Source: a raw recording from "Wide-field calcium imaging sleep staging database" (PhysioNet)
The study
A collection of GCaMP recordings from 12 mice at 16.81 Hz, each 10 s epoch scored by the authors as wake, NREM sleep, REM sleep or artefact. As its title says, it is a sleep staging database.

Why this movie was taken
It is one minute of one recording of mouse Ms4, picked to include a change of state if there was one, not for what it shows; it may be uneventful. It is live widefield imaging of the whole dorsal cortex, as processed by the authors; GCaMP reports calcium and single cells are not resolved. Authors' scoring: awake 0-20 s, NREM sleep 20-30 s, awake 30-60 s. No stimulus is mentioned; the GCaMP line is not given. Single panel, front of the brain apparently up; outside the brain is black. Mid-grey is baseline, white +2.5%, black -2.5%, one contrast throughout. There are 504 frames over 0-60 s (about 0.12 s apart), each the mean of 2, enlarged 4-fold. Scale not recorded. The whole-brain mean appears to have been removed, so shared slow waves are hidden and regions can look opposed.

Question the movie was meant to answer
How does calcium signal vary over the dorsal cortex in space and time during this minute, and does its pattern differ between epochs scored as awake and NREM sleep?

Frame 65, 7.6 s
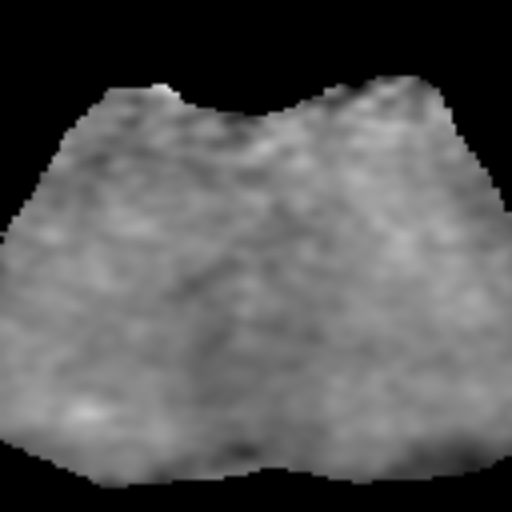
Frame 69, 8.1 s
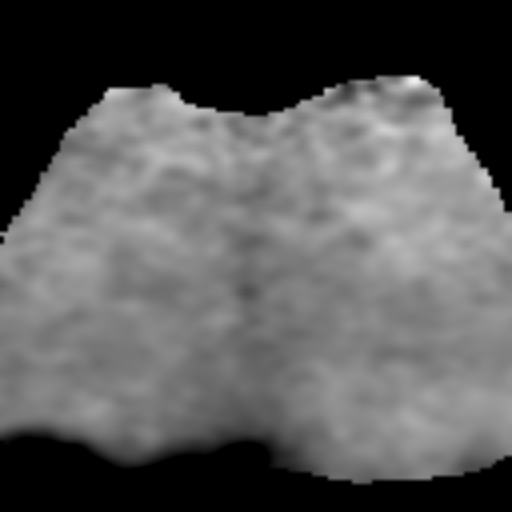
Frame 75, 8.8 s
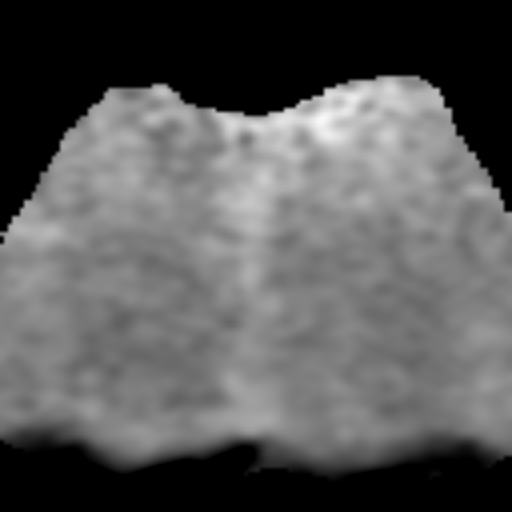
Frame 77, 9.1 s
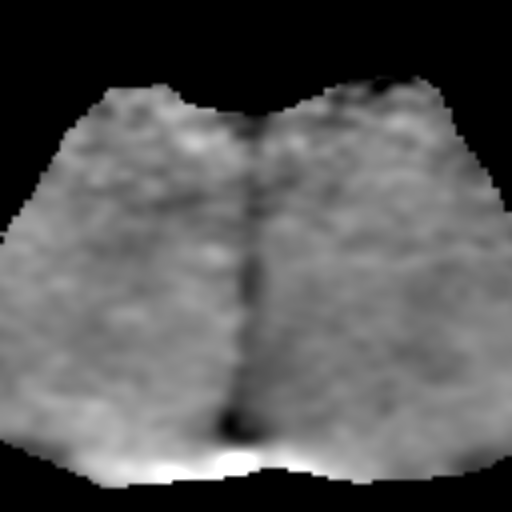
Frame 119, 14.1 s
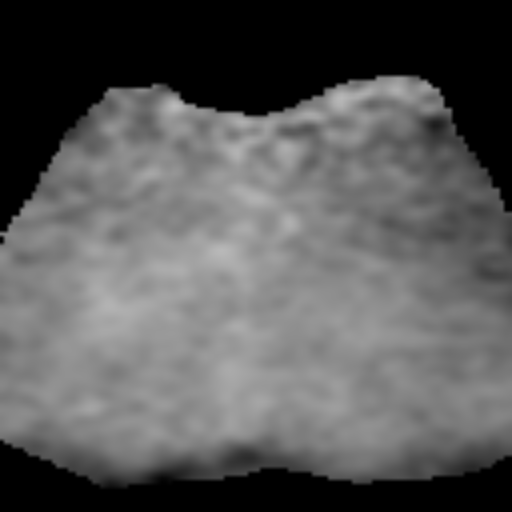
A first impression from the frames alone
Sensorimotor rises are followed about 1.5-3.5 s later by a low in roughly the same cortex. Seen: the 8.3-8.6 s rise is followed by an anterior-lateral low of about -0.5% at 9.9-10.3 s. The 18.4-19.3 s rise is followed by a lateral low at 20.6-21.1 s, the 33-34.7 s rise by one at 37.0-37.7 s, and the 46.5-47.2 s rise by mirrored sensorimotor lows at 49.5-50 s. In the first two cases the low is on the side that led the rise. The notes report these lows separately and do not link them. Known: active cortex receives more blood after a delay of seconds, and haemoglobin absorbs fluorescence. Inference: this may be residual haemodynamic signal, so that the 'lows' partly report neurovascular coupling. Post-activity suppression, movement, high-pass filter undershoot and mean removal remain possible. The 30.5 s rise is not a clean test because activity rebuilds by 33 s.

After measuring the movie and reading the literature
Right-sided dips after activity bursts, cause unknown
In one minute from one mouse, four of four bursts of brightness in the right front-side cortex were followed a few seconds later by a small dip, but the left side and five other movies showed no consistent dip, and these data cannot say whether blood, movement or nerve activity caused it.

First, what cannot be tested: no haemoglobin channel, behaviour record, unfiltered data or full recording is available, so the cause is open.

The reader saw sensorimotor rises followed by lows in roughly the same cortex and suspected delayed blood absorption. Part is there. In right antero-lateral cortex, 4 of 4 chosen rises (+0.56 to +0.75%) are followed at 1.5-3.5 s by values of -0.18 to -0.36%, below random times (P 0.003) and below 300 surrogates. The box was chosen around these events and 12 box-by-movie tests were made. A distinct trough inside that interval follows only 3 of 4 and a low also precedes 2 of 4; one trough comes at 4.0 s.

The rule as written does not hold. The left side rises too, but gives -0.10, +0.14, -0.23 and -0.03% (P 0.33). Over all antero-lateral blocks the effect is borderline. Lows do not mirror rises pixel by pixel, with the wrong sign at 46.5 s, nor scale with their size (n = 4). Of five other movies, two from this mouse, none shows a consistent bilateral low; isolated partial hits are listed. A large injected dip would usually have been caught, a small one not.

I had favoured a front-back swing. The missing test went against it: the front-back score is low after 2 of 4 events, and the right low stays after removing that pattern. So it is a local, right-sided feature. Right cortex also leads in 3 of 4 events, as the blood idea would like, but the low is deeper on the right even when the left leads.

Blood remains possible. Delays fit. A vessel-like line tended to brighten rather than darken after rises, but in only 2 of 4 low windows, and that readout is ambiguous. Movement is also possible, since rim and midline change at the rises. An ordinary lull of neural activity is my leading guess, at about 35%.

Could processing make it? Each frame is the mean of two and the contrast does not clip, so display and averaging are unlikely causes. Mean removal shifts the interior by only 0.04-0.09% at the lows, yet two of three local references are borderline. Filter undershoot is untested. The minute is an excerpt chosen for a state change, so four events say little about the recording.

The nearest paper opened, PMC5648115, already describes a delayed blood-driven fall in uncorrected GCaMP and its removal. What is left is a small, one-sided, unrepeated dip of unknown cause.

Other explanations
1) Residual delayed blood absorption (the reader's idea), about 30%. For: published delays, HbO2 about 0.65 s behind evoked GCaMP (PMC5648115), awake blood volume about 1.2 s behind spiking (PMC7758068); low on the leading side in 3 of 4 events; local, survives removal of broad patterns. Against: no size scaling (n = 4), poor and in event 4 reversed site match, left rises of similar size at 33.9 and 46.7 s without a consistent low, no repeat. A vessel-like line became brighter than its flanks after right rises (r +0.37 at +1.7 s), not darker; weak evidence, since it was brighter in only 2 of 4 low windows (-0.02, +0.19, 0.00, +0.20), unlabelled vessels look bright when tissue dims, and correction can overshoot.
2) Movement or displacement, about 15%. Rim and midline change sharply at the rises. No movement record; frames with rim displacement could not be removed without losing every event.
3) Mean removal or temporal filtering, about 10%. Interior mean at the lows is only -0.04 to -0.09%, and right minus sinus stays low (P 0.013), but right minus right-medial (P 0.08) and right minus right-posterior (P 0.06) are borderline, and the 46.7 s event is near zero in all three (0.00, +0.06, 0.00). Causal filter undershoot is untested; it should also affect the left.
4) Chance and selection of windows after looking, about 10%.

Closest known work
Nearest: PMC5648115 (passages read). GCaMP6 widefield imaging at 16.8 Hz, ratiometric 523 nm correction and global signal regression, resembling this dataset (same pipeline is inferred). Text and Fig 2C caption: raw fluorescence rises then falls rapidly as blood absorption grows, and correction removes this. Same: rise then delayed fall by haemoglobin. Differs: stimulated, anaesthetised, corrected trace returns to baseline.
PMC5003860 (passages read): uncorrected awake whisker response at 1.7 s dominated by negative blood contrast; only minor vessel artefacts after correction. Differs: stimulus average.
PMC7758068 (passages read): blood volume lags awake spiking by about 1.2 s; fidgeting drives spontaneous neural and blood signals. No GCaMP dip.
PMC12119086 (abstract and some passages): occlusion signals in GFP mice are as large as sensor signals and vary by region and behaviour.
Left as new: only that a right-sided low remains in processed spontaneous data in one minute, cause unknown; not a finding by itself.

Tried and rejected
Front-back swing as the explanation: rejected in a check, although the event-average map does look front-dim, back-bright at 2-6 s (rise-map correlation about -0.1 to -0.65). Rise-low map correlation against other windows: ordinary. Block-wise peak-triggered averages with surrogates: borderline only in the main movie; the script stopped when Ms6 gave no antero-lateral events and the rim check was rerun in a check. Rim against interior r -0.82: largely forced by zero-sum referencing, so not used as evidence of leakage. Re-referencing to the interior mean: right lows shrink to -0.12 to -0.15% over the broad anterior area but do not vanish. Sinus and local-difference references. Vessel template from 46.2 s: mostly noise and midline, so not used as a blood readout. The sinus is darker during right rises (r -0.56) and slightly brighter later (+0.25 at 1.7 s), but it can move and carry blood.

